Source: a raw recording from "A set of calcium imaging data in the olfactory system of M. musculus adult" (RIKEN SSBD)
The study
In vivo two-photon GCaMP imaging at several levels of the adult mouse olfactory system (sensory neuron cell bodies, their axon terminals in glomeruli, and mitral/tufted cells), comparing activity during nasal airflow and during odors at several dilutions.

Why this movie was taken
It is one recording of a butyric acid series, not chosen for what it shows. The mouse is tracheotomized, with artificial sniffing at one cycle per 0.6 s (inferred). GCaMP3 (brighter when calcium rises) is in mitral/tufted cells, probably their dendrites in glomeruli (inferred); no structure is labelled. Odor: butyric acid 1:100 (inferred from the file label), for 12 s. Stimulus times were not recorded; onset near 55 s is inferred from signal timing in sampled trials of the series, so offset would be near 67 s. Both panels show the same 457 x 24 µm strip, 0.66 µm per pixel. Top: fluorescence, fixed contrast, lightly smoothed. Bottom: dF/F against the 48-53 s mean, blurred by 4 µm: black no change, red +30%, yellow +80%, white +150% or more, blue -25%, cyan -50%. The 260 frames, 0.108 s apart, each average 3 scans and cover 48.0-75.9 s of an 81 s recording. Detector offset is not subtracted; motion and bleaching are not corrected, so tissue shifts can mimic dF/F changes.

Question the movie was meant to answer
Does calcium signal in this strip change around the odor period, and if so where, when, in which direction, and with any relation to the sniff cycle?

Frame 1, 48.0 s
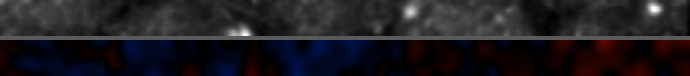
Mitral and tufted cells are the output neurons of the olfactory bulb, and each typically sends one apical dendrite into a glomerulus, where axons of sensory neurons sharing one receptor release glutamate onto it. Spikes and synaptic input let calcium into the tuft, and GCaMP3 brightens. Periglomerular and short-axon cells, unlabelled here, inhibit both the tufts and the sensory terminals, so an odor can raise calcium in some glomeruli and lower it in others. In other work, airflow alone also drives sensory neurons mechanically, giving the bulb a sniff-locked rhythm; here the artificial sniff repeats every 0.6 s. The experiment asks how strong butyric acid changes this airflow-driven state.

About 7 s before the inferred odor onset, the output neurons are in their baseline state. Mottled, moderately fluorescent neuropil, probably several glomerular tufts separated by darker gaps, fills the strip. A few compact bright spots are perhaps somata or filled processes with high resting calcium or much indicator. Calcium differs only weakly from the baseline mean, slightly low over one half and slightly high toward the opposite end. That could be ongoing sniff-related activity, noise or slight tissue movement; one frame cannot separate them.

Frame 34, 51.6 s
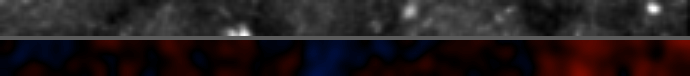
The output neurons are already paced by airflow: tuft calcium rises and falls once per 0.60 s, matching the inferred sniff. Tufts beyond the dark gap swing by about 5% either side of their mean, peaking up to 8% above it. Those between the mid-strip bright spot and the gap swing by nearly 3% and peak about 0.06 s earlier. The middle neuropil swings by nearly 4% in almost opposite phase, peaking about 0.26 s before the far tufts, and the opposite third hardly oscillates, at about 1%. No tuft shows a step or sustained surge.

Tissue motion explains this poorly, because the compact spots shift by only about 0.1 µm or less in step with the sniff and neighbouring regions peak at different times. In other work, airflow alone drives sensory axons in about half of all glomeruli, to differing degrees [PMC13116878]. Receptor-specific mechanical drive, reshaped by local inhibition, would therefore explain both the different strengths and the different phases; that cause is inferred, since only the output neurons are labelled.

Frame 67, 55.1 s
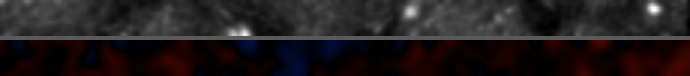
The output neurons keep their airflow-driven rhythm unchanged, and no glomerular tuft shows an odor response by 55.1 s. Far-end tufts still swing by about 5% with each 0.60 s sniff, the tufts on the near side of the gap by nearly 3%, and the middle neuropil by nearly 4% in almost opposite phase. Each keeps the amplitude and phase it had over the first seconds, so the weakening of far tufts at 54.8-55.0 s is one ordinary trough, not inhibition.

A rhythm this regular over some twelve cycles makes noise or slow drift a poor explanation, and gives each region a stable airflow-driven baseline against which odor can be judged.

The lack of a step fits an inferred onset near 55 s. Even after the valve opens, butyric acid must be drawn in, bind receptors and trigger the cAMP cascade in sensory neurons, whose glutamate release must then raise tuft calcium enough to brighten GCaMP3. The odor has probably not arrived, or has only just done so.

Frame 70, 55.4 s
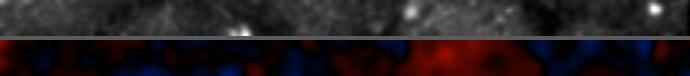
The output neurons of one glomerulus probably begin to respond to the odor. The tufts between the bright spot past mid-strip and the dark gap stay near baseline through 55.3 s, then rise together within one 0.11 s frame, mostly by about 10-25% and most strongly near the bright-spot side. The rise spans roughly 80 µm, about one glomerulus, and stops near the dark gap. Such a sharp, confined start suggests that sensory axons carrying one receptor release glutamate nearly together. In other work, gap junctions and glutamate spillover also synchronize sister mitral and tufted cells.

Tissue motion is a weaker explanation, because the compact spots hold position and neighbouring tufts do not brighten alike. Still, this is one frame and could be an unusually strong airflow-driven transient; persistence must decide. The timing fits the inferred onset, though that onset itself came from signals like this. A small rise at the opposite edge, and the far-end tufts' slip slightly below baseline, are too weak to call excitation or inhibition.

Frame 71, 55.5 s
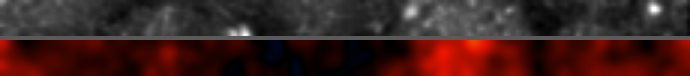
The output neurons of the first glomerulus drive their calcium higher. Their tufts, between the bright spot and the dark gap, roughly double their rise to mostly 20-30%, with one patch near 40%, and fine bright points, probably dendritic branches, stand out in the neuropil. This continued climb argues against a one-frame flicker, and probably reflects sustained glutamate input and spiking, with GCaMP3 still catching up.

Tufts beyond the dark gap and in the opposite third of the strip now join, mostly by about 10-15%, and more at the opposite edge. The middle neuropil stays near baseline, which argues against a uniform brightness change, and the compact spots hold position, although a slight focus shift remains possible. The 0.1 s lag may mean that sensory input reaches these glomeruli later or more weakly; a weak rise also takes longer to detect. Both frames fall within one sniff, so a strong airflow-driven transient is not yet excluded.

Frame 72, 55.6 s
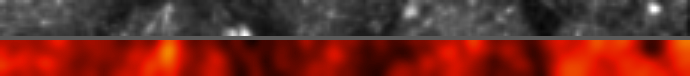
The output neurons of several glomeruli now raise calcium, and the lead passes from the first glomerulus to its neighbours. Tufts beyond the dark gap climb from about 10% to mostly 30-40%, while the opposite third reaches roughly 15-35%, peaking near 50% along a streak that brightens in the neuropil, probably a dendritic process. The middle neuropil joins last and more weakly, by about 15%. The first glomerulus pauses rather than climbing further, holding near 20%.

Staggered rises could reflect different sensory input latencies, with periglomerular inhibition perhaps briefly checking the early responder; GCaMP3 also blurs such short steps. The middle's rise means that nearly the whole strip is now brighter, but regions differ severalfold, start at different times and include one that has stopped rising, while the compact far-end spot stays near baseline. Together these argue against a uniform brightness change. Without a full sniff cycle, a strong airflow-driven transient is not excluded, although the far tufts are already several times above their pre-odor sniff peaks.

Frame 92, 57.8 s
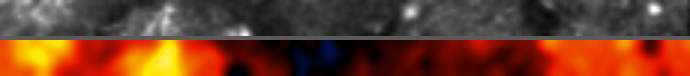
The output neurons enter a strong, sniff-paced odor response. The first glomerulus surges to about 50% at 56.1 s, then gives weaker volleys of about 40%, 25% and 20% on the next three sniffs, so its drive adapts or is curbed within some two seconds. Tufts beyond the dark gap instead build, peaking at about 60-70% on every sniff from 56.3 s and falling to about 35% between. The opposite third rises more steadily, with parts near 80-100% around the streak. Renewal with each sniff points to repeated glutamate release and excludes a single airflow transient.

Far tufts peak about 0.2 s after the first glomerulus, a third of the cycle, extending the order seen at onset. GCaMP3's slow decay probably carries calcium over from one volley to the next.

The middle neuropil answers mainly the first odor-laden sniff, rising to about 30% at 55.9 s and draining to baseline by about 57.3 s without a second volley. Patches then slip slightly below baseline. Periglomerular or short-axon inhibition could cut it off, or its sensory input could itself be brief; the compact spots hold position.

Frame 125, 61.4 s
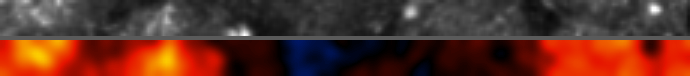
The output neurons settle from peak drive into a weaker, maintained response that stays strongly sniff-paced. Tufts beyond the dark gap still fire a volley each sniff, easing from peaks near 65% and troughs near 37% to about 55% and 27%. The first glomerulus continues too, with small volleys near 16% that drain to about 5%. In the opposite third, the brightest parts around the streak and near the strip's edge fall from about 80-100% to 70%, and the neuropil between them from about 25% to 17%. Sensory adaptation could explain the decline, as could the GABA- and dopamine-mediated inhibition of sensory terminals known from other work [PMC7304284]. Bleaching alone could not lower regions so unequally.

In the middle neuropil, patches below baseline merge into a zone about 35 µm wide, roughly 5% down. More tellingly, its pre-odor sniff rhythm has vanished, from swings of nearly 4% to under 0.5%. Bleaching or slight defocus would hardly abolish a rhythm that neighbours keep, so suppression of airflow-driven activity is the better reading. Lateral inhibition could do this. So could weaker sensory input: in other work, suppressed mitral and tufted calcium nearly always came with suppressed glutamate input [PMC8059884].

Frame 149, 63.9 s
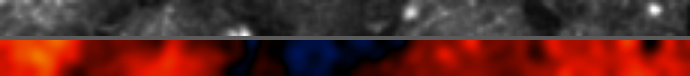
The output neurons keep a sniff-paced odor response, with different glomeruli peaking at fixed, different times in the 0.60 s cycle. The first glomerulus leads, cycling between about 5% and 16%. Tufts beyond the dark gap follow about 0.16 s later, between about 25-30% and 55%, and the streak in the opposite third about 0.2 s after that, with smaller and less regular swings. During pre-odor airflow the first glomerulus led the far tufts by only about 0.06 s. Most of the extra lead comes from the first glomerulus advancing, by about 0.1 s, so odor shifts its timing as well as its strength. Shorter sensory latency under odor or different periglomerular inhibition could cause this.

The opposite third eases: successive peaks around the streak fall from nearly 60% at 62.5 s to about 35% at 63.7 s, so adaptation continues beneath the rhythm. The middle neuropil stays about 5% down at every phase and still lacks its own rhythm, as expected for tonic suppression. A slight tissue shift at 61.8-61.9 s distorts the compact spots but cannot produce an order repeated on every sniff.

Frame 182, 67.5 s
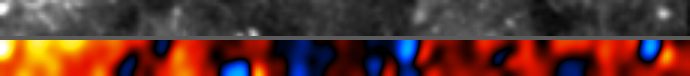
The output neurons maintain a slowly weakening, sniff-paced odor response through 67.2 s. Tufts beyond the dark gap still fire a volley on each sniff, easing from about 52% to 45%. The opposite third declines from about 40% to 30% near the edge and from about 30% to 25% around the streak. The first glomerulus holds volleys of 16-17%, and the middle neuropil stays about 5% down without a rhythm. The decline is gradual and unequal, fitting continued sensory adaptation or presynaptic inhibition, with bleaching perhaps adding a little.

From 67.4 s the tissue itself moves. By 67.5 s the streak and compact spots have shifted together about 5-6 µm toward the far end, several spots dim, and a new bright structure enters at the opposite edge, so the focal plane probably changes too. The paired gains and losses beside the spots, and the apparent surge in the opposite third, therefore cannot be read as calcium changes. The mouse may have moved or swallowed. Its closeness to the inferred odor offset is probably coincidence, since repeat trials show no such jerk then. No off-response can be judged from this frame.

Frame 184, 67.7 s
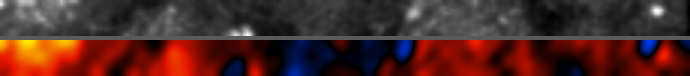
The tissue is returning toward its earlier position, so much of the change over this 0.2 s is mechanical recovery. The compact spots and the streak slide back about 3-4 µm by 67.7 s, leaving them some 2-3 µm out of place, and the bright structure leaves the opposite edge. This supports a brief movement, perhaps a swallow or twitch, that has not fully reversed.

Beneath it, the output neurons beyond the dark gap miss their volley. Their tufts sink from about 18% to 10%, when the sniff phase should have lifted them to about 40%, and realigning the tissue does not restore the rise. Repeat trials without any jerk also lose most of this volley at the same point, so falling odor drive is more likely than defocus and fits an offset near 67 s. The first glomerulus still gives a normal-sized volley of about 20% at 67.6 s. Tufts near the opposite edge remain clearly active at about 45%, although the passing shift distorts their level, and the middle neuropil stays slightly low.

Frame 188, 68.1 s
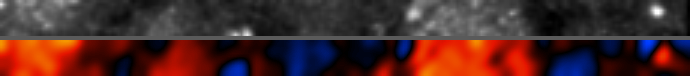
The output neurons of the first glomerulus suddenly raise calcium together. Their tufts drain to about 8% by 68.0 s, then jump to roughly 35-45% within one 0.11 s frame. That is more than twice the 16-17% volleys of the sustained odor period and close to the response to the first odor-laden sniffs. The rise fills the glomerulus and stops at its borders while the compact spots hold still, so a synchronized glutamate volley and spiking are more likely than motion.

The timing matches this glomerulus's place in the 0.60 s sniff cycle, so what changes is the strength of an existing rhythm. Repeat trials show the same jump at nearly this time without a tissue jerk, so the earlier movement is unlikely to cause it. If the odor has just ended, lost inhibition could unmask airflow drive or relieve saturation; this remains a guess.

Meanwhile, calcium in the opposite third eases to about 40% at the edge and 15-20% farther in. Tufts beyond the dark gap sink to baseline, their volley missing, while a dim patch beside the gap follows the residual displacement. This fits waning odor drive.

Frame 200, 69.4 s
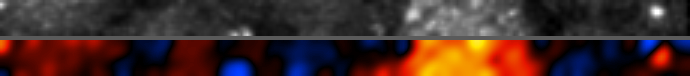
The output neurons of the first glomerulus now fire a strong volley with each sniff, while the odor-driven response elsewhere dies away. Peaks at 68.2, 68.8 and 69.4 s, one sniff apart, grow from about 40% to 50% and then 53% across the glomerulus, with parts above 60%. Calcium jumps within 0.2 s and falls more slowly to about 20%, as expected for abrupt glutamate release and spiking followed by calcium clearance and GCaMP3 decay.

The tissue now holds still at its slightly shifted position, and repeat trials without a jerk show the same growing volleys and raised troughs, so displacement is not the cause. Peaks far exceed the pre-odor rhythm, so this is more than a return to airflow drive. Odor-recruited inhibition may have lifted. Alternatively, dilute residual odor may drive this glomerulus better than the full stimulus, as in other work where many mitral and tufted glomeruli respond less as concentration rises [PMC11908152].

Tufts in the opposite third decline to about 13% near the edge and 5% around the streak, fitting odor clearance, and far tufts sit near baseline. The middle neuropil stays about 6% down without its rhythm. Repeats show this too, so displacement is not needed to explain it, though slow recovery or bleaching may contribute.

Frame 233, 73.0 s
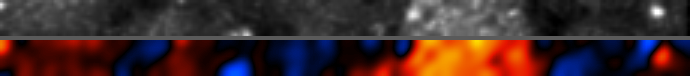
The output neurons of the first glomerulus fire a full volley on every sniff for six more cycles, with calcium draining in between. Peaks reach about 55% at 70.6 s and ease to 47% by 73.0 s, while troughs stay near 22-28%, so clearance is incomplete before the next glutamate release. Nearly four seconds of undiminished, then slowly waning, volleys make a brief intrinsic rebound less likely. Renewed sensory drive with inhibition lifted, or residual dilute butyric acid that no longer suppresses or saturates this input, fits better; these remain guesses.

Tufts beyond the dark gap are back to an airflow-like rhythm, swinging by about 4% around baseline and peaking about 0.16 s after the first glomerulus. The first glomerulus keeps the advanced timing it had under odor, rather than returning to its pre-odor phase.

Tufts in the opposite third level off near 10-15% at the edge and about 5% around the streak, and residual misalignment may hold some of that. The middle neuropil stays about 6% down and almost without its pre-odor rhythm, so its suppression seems to outlast the odor.

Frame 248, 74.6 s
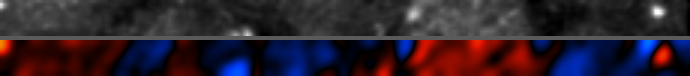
The output neurons of the first glomerulus still fire with each sniff, and their calcium falls between volleys. Their tufts peak at about 47%, 43% and 42% at 73.0, 73.6 and 74.2 s, one cycle apart, and drain to about 18% at 73.4 and 74.0 s and 15% at 74.6 s. With the compact spots still, this is repeated glutamate release separated by calcium clearance, rather than continuous firing or motion. Both peaks and troughs are sinking, so the post-odor drive is waning slowly; the low last frame is a trough, not its end.

Tufts beyond the dark gap keep their small airflow-like rhythm, about 3-4% either side of the mean, rising to about 2% above baseline at 73.2 s and about 2% below it at 73.7 and 74.4 s. Those moments follow the first glomerulus by its usual lag. Their mean now slips a few percent below baseline, as it does in repeat trials; weak post-odor suppression or bleaching could do this. The opposite third (about 10% at the edge, near zero around the streak) and the middle deficit barely change.

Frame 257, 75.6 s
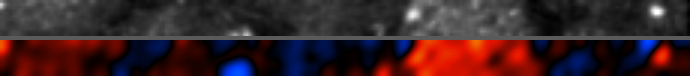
The output neurons of the first glomerulus complete two more sniff-locked volleys. Their tufts jump from about 15% at 74.6 s to 41% at 74.8 s, sink to about 16% by 75.2 s, then leap to about 37% at 75.4 s before easing. The spacing matches the 0.60 s sniff, and the fast rise and slower fall fit brief glutamate-driven spiking followed by calcium clearance and GCaMP3 decay. Each peak is slightly lower than the one before, continuing the slow wane. The raised troughs probably reflect incomplete clearance.

Tufts beyond the dark gap swing from about 9% below baseline to 2-3% below at 74.9 and 75.6 s, just after each jump, so they keep their usual lag and a modest airflow-driven rhythm. Their mean now lies about 5% below its pre-odor level. The opposite third (about 10% at the edge, near zero around the streak) and the middle deficit barely change.

Thus, some 8 s after the inferred offset, one glomerulus remains strongly sniff-driven while the others' odor excitation has ended. Whether residual odor or lifted inhibition sustains it stays unresolved.

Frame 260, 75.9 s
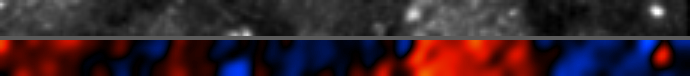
The output neurons of the first glomerulus begin one more sniff-locked volley as the sequence ends. Calcium in their tufts drains from about 27% to 14% above baseline over 0.2 s, then climbs back to about 25% within one 0.11 s frame, roughly 0.5-0.6 s after the previous jump. The compact spots stay still, so renewed glutamate-driven spiking after calcium clearance explains this better than motion. The volley's final height is not captured.

Tufts beyond the dark gap sink to about 9% below baseline as the first glomerulus jumps, the trough that regularly precedes their lagging rise. The opposite third and middle neuropil change little.

Across the recording, airflow paced several glomeruli at different phases before odor. Odor then excited them with a clearer order, silenced the middle's rhythm after one brief response, and left one glomerulus more strongly sniff-driven afterward than during sustained odor. Repeat trials show the same sequence, so it is reproducible and not a product of the tissue jerk. Without a blank trial or valve record, lifted inhibition and residual odor cannot be separated.

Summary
Mitral and tufted cells receive glutamate from sensory axons in glomeruli, while local interneurons restrain both partners; tuft calcium reports the balance. Before odor, airflow already paced several regions at 0.60 s, by about 5% beyond the dark gap, nearly 3% in the first glomerulus (between the mid-strip bright spot and the gap) and nearly 4% in the middle neuropil, there in almost opposite phase. At 55.4 s the first glomerulus brightened, followed within about 0.2 s by every other region. It peaked near 50% at 56.1 s, then shrank over four sniffs to volleys of about 16%. Tufts beyond the gap fired 60-70% volleys and parts of the opposite third reached 80-100%, both then easing unevenly, probably through adaptation and presynaptic inhibition. The middle answered mainly the first sniff, with about 30%, then fell about 5% below baseline and lost its rhythm.

After a last volley at 67.2 s the far tufts fell silent and the opposite third faded. Around 67.5 s the tissue jerked about 5-6 µm and never fully realigned. From 68.1 s the first glomerulus fired strong volleys, growing to about 55% by 70.6 s and waning to about 37% at 75.4 s, with troughs near 15-28%.

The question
Yes, for this strip. Calcium rises from 55.4-55.6 s in all regions, stays raised beyond the gap and in the opposite third until about 67 s, and then largely fades; the first glomerulus instead strengthens from 68.1 s. The middle goes up, then down. Its lost rhythm supports real suppression, though bleaching may add to the small deficit.

Sniff relation is clear throughout. A 0.60 s rhythm is present before, during and after odor. During odor, far tufts swing about 13% either side of their mean, nearly three times their airflow rhythm; afterward they return to about 4%, while the first glomerulus swings about 14%, over five times its own. Three repeat trials show the same sequence, without the jerk at offset. Sniff phase is not anchored to a recorded airflow, and without a valve record or blank trials, with onset inferred from similar signals, attribution to odor remains inference.

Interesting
1. The first glomerulus is driven harder after odor than during sustained odor, and nearly as hard as by the first odor-laden sniffs. Repeats exclude the jerk as the cause. Odor-recruited inhibition may have lifted, or falling concentration may have relieved saturation; in other work many mitral and tufted glomeruli respond less as concentration rises [PMC11908152]. Measure odor at the nostril, image its sensory terminals, and block GABA receptors locally.

2. Glomeruli peak in sequence during odor: the first glomerulus, tufts beyond the gap 0.16 s later, then the streak in the opposite third about 0.2 s after that. Odor advances the first glomerulus by about 0.1 s relative to airflow alone, and it keeps that timing afterward. Receptor latency or inhibition could set this order, perhaps as a timing code. Confidence is high for the first two, moderate for the third. Image faster with recorded sniffs, and vary concentration and sniff rate.

3. The middle neuropil gives one brief response, then loses its airflow rhythm and does not regain it by the end. Lateral inhibition is one explanation; reduced sensory glutamate is another, favoured for suppressed glomeruli in other work [PMC8059884]. Confidence in suppression is moderate, in its cause low. Image glutamate and calcium together, with blank trials, then silence short-axon or periglomerular cells.

